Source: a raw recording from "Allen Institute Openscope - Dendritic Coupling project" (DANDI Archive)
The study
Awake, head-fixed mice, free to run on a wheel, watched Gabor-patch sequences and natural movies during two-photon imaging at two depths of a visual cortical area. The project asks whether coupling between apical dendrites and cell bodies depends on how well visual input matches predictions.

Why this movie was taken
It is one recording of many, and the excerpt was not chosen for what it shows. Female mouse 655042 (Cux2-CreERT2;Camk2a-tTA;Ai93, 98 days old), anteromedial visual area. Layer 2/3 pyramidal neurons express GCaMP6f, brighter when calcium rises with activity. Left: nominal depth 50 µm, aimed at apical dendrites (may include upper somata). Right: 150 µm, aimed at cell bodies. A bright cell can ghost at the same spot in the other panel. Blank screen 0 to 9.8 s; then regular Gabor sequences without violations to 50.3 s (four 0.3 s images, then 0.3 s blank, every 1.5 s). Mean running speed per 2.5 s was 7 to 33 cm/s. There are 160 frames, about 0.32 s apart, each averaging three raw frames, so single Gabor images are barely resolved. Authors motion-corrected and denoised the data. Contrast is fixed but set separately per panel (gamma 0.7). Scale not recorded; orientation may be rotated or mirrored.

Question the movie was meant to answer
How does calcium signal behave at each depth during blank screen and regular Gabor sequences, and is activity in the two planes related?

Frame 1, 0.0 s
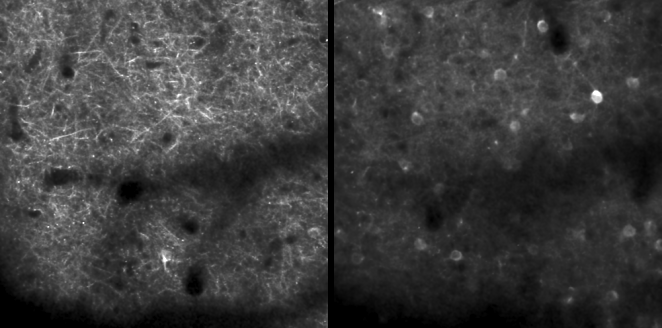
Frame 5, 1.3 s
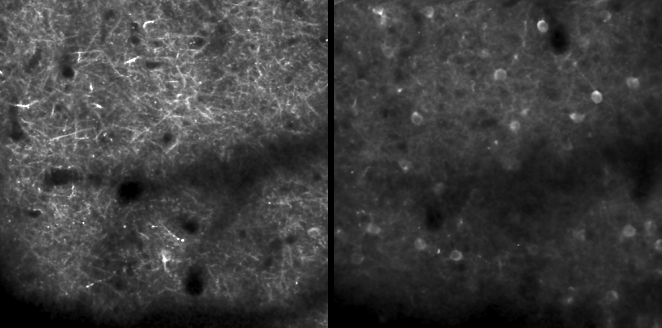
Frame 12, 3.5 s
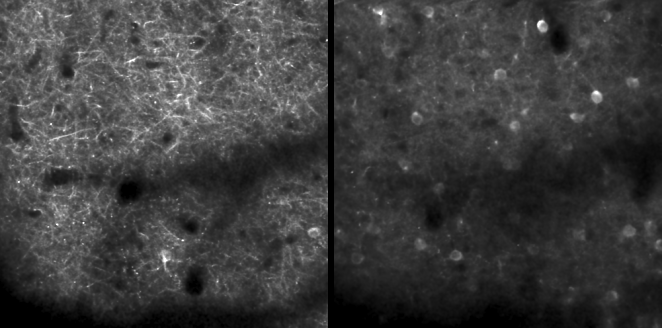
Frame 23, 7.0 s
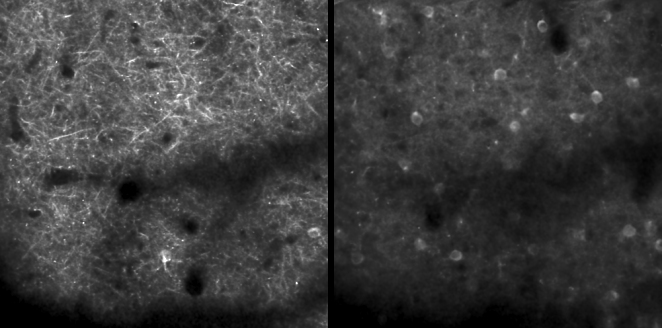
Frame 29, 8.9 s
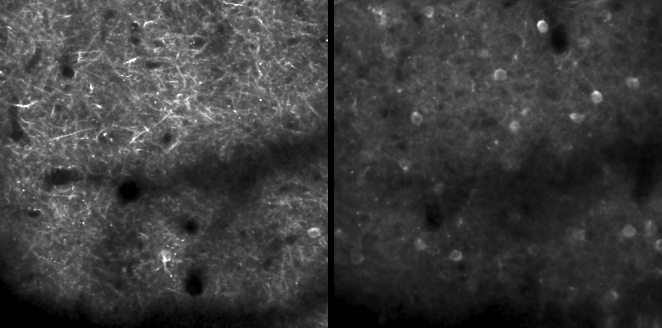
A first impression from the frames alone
One neuron, not several: the same deep soma fires sporadically, then switches to large, sequence-paced bursts. Frames: the close-up shows the soma that is bright at 0 s, flares at 11.4 s, is bright at 34.5 s and saturates at 37.9, 41.4, 45.5 and 47.1 s in one fixed place. The notes treat these partly as a 'second' and a 'larger' soma. Before about 37 s its bursts are isolated and moderate; afterwards they are much larger, and a proximal process becomes clearly visible. From noted times and an assumed grid of 9.8 s plus multiples of 1.5 s, bursts at 37.9, 39.5, 40.8-41.1, 43.9-44.3, 45.5 and 47.1 s all start about 1.0-1.3 s after a sequence onset. The skipped sequence is then the one from about 41.3 s, not 42.3 s as a note says. Inference: one cell changes firing mode during unchanged regular stimulation, through plasticity, growing expectation of the last image, or arousal. Seven cycles chosen after the fact are weak evidence.

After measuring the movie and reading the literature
One cell's late burst run, stimulus pacing unproven
One nerve cell, weakly active early in a 50-second recording, gave six bursts near the end, five of them clearly brighter than any before, but six bursts are too few to show that the repeating pictures set their timing or that the cell changed its way of firing.

What cannot be decided comes first. The whole session, the orientation of each sequence and pupil size are not available, so neither a lasting change of firing mode nor its cause can be tested. The clip was also cut at 50 s, which alone can make one late bout look like a switch.

The first reader was right that this is one neuron. The soma stays in place, and its process and halo brighten with it. Five of six late bursts exceed every earlier peak in surrounding pixels that never saturate: early peaks of 27 to 83 units, late ones of 265, 155, 259, 38, 263 and 150. If the changepoint is allowed to be chosen afterwards, this is p = 0.17 or 0.009 depending on whether small events are counted.

Timing is weaker. Six of six late bursts start 0.8 to 1.15 s after an assumed sequence onset, but the window was chosen after the fact and the other two Gabor-period bursts are out of phase. All eight give p = 0.067 in the soma and 0.04 in the halo. Three-frame averaging of random bursts rarely creates such locking (0.5% of simulations), which counts for real regularity. But a cell bursting by itself near every 1.5 s, with modest jitter, looks equally locked in 4 to 36% of runs, and shuffling the observed intervals does so in 28 to 35%. Regular bursting is therefore not separated from stimulus locking. Half-rise times run about 0.27 s early after averaging, so no particular image can be named.

Display clipping and denoising distort burst shape: the trace dips below baseline just before large bursts. They do not explain why bursts occur.

Before the bout the cell was active in the blank and nearly silent from 13 to 34 s. Other cells flared in the bout, but coincidence was not significant (p = 0.16). Comparable changes occurred in 21 of 56 high-variance regions, 10 upward and 11 downward. Another session of this mouse has two late-starting cells; two other mice have none. Running does not explain the trace at the available resolution.

My reading, by inference, is an ordinary bout in one sparsely active neuron, possibly with sequence-phase dependence. Plasticity and expectation have no specific support. The record does not report this, and I found no paper on the dataset. The nearest opened work, PMC10849505, reports time-locked sequence activity and within-session drift in V1 populations; only this cell's possible change within seconds would be new.

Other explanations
Probabilities are judgements; about 4% is left unassigned.
1. True sequence-phase-locked responses during a high-gain bout (about 20%). For: late vector strength 0.89-0.90; paced rises p 0.006; uniform random bursts put through the same 3-frame averaging reach 0.89 in only 0.5% of 612 simulations. Against: 2 of 8 Gabor bursts out of phase; interval permutation gives equal or better locking 28% (soma) to 35% (halo); a self-paced 1.5 s train with 10-20% jitter does so in 4-36% of runs, though other mean intervals or more jitter rarely do; testing over 56 regions uncorrected; plane means not paced (p 0.17, 0.20). Circular shifts leave vector strength unchanged, so they cannot decide this.
2. Stimulus change (about 5%): orientation may vary between sequences, as in a related earlier dataset. For: two sessions of this mouse show recruitment about 27 s after Gabor onset. Against: no comparable turnover near 36.8 s in two other mice. Untestable without the log.
3. Plasticity or expectation of the last image (about 4%). Nothing specific for it; no comparison stimulus; bout over by about 48 s; not assignable to an image, since simulated half-rises run 0.27 s early.
4. Running or arousal (about 4%). Running r 0.20, 35% of shifts as strong, only 20 coarse bins; pupil untested.
5. Artefact as the whole explanation (about 1%).

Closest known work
NEAREST: PMC10849505 (opened, passages): layer 2/3 cells in mouse V1 during ABCD grating sequences; activity time-locked to elements and grey gaps, slow within-session drift, more stimulus-locked timing after days of training. Same: repeated sequences, within-session change. Differs: V1, populations, days. Left as new: only one cell's possible change within seconds in AM, which is unproven.
PMC10860604 (opened, passages): Gabor sequences, changes within session and over days in somata and dendrites. Differs: V1, averages, pattern violations.
PMC10192216 (opened, passages): same style of 1.5 s Gabor sequences; mean orientation random per sequence there. Unknown for the 'fixed' block here.
PMC8376248 (opened, passages): layer 2/3 ensembles in awake mice in spontaneous and evoked activity, some transient. Differs: days to weeks.
PMC8967903 (opened, passages): VISam cells with positive and negative running correlations. Differs: no burst bouts.
PMC9481246 (opened, passages): behavioural variability contributes to apparent drift.

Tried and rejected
Motion, focus shift or brightness drift as the cause: rejected. Crosstalk from the shallow plane: unlikely, since the shallow trace is a much weaker copy at nearly the same position. Running: no better than shifted traces. Alternation with the bright neighbour at 542,26: r -0.24, shifted-trace p 0.11, not established. Plane-wide pacing: not significant. Simultaneous multi-cell recruitment: p 0.16; a first attempt failed on an index error. Blank-screen 1.5 s rhythm: not upheld by the unsaturated trace. Clipped trace and ghost not used as linear measures: the ghost misses the 7.6 s burst.

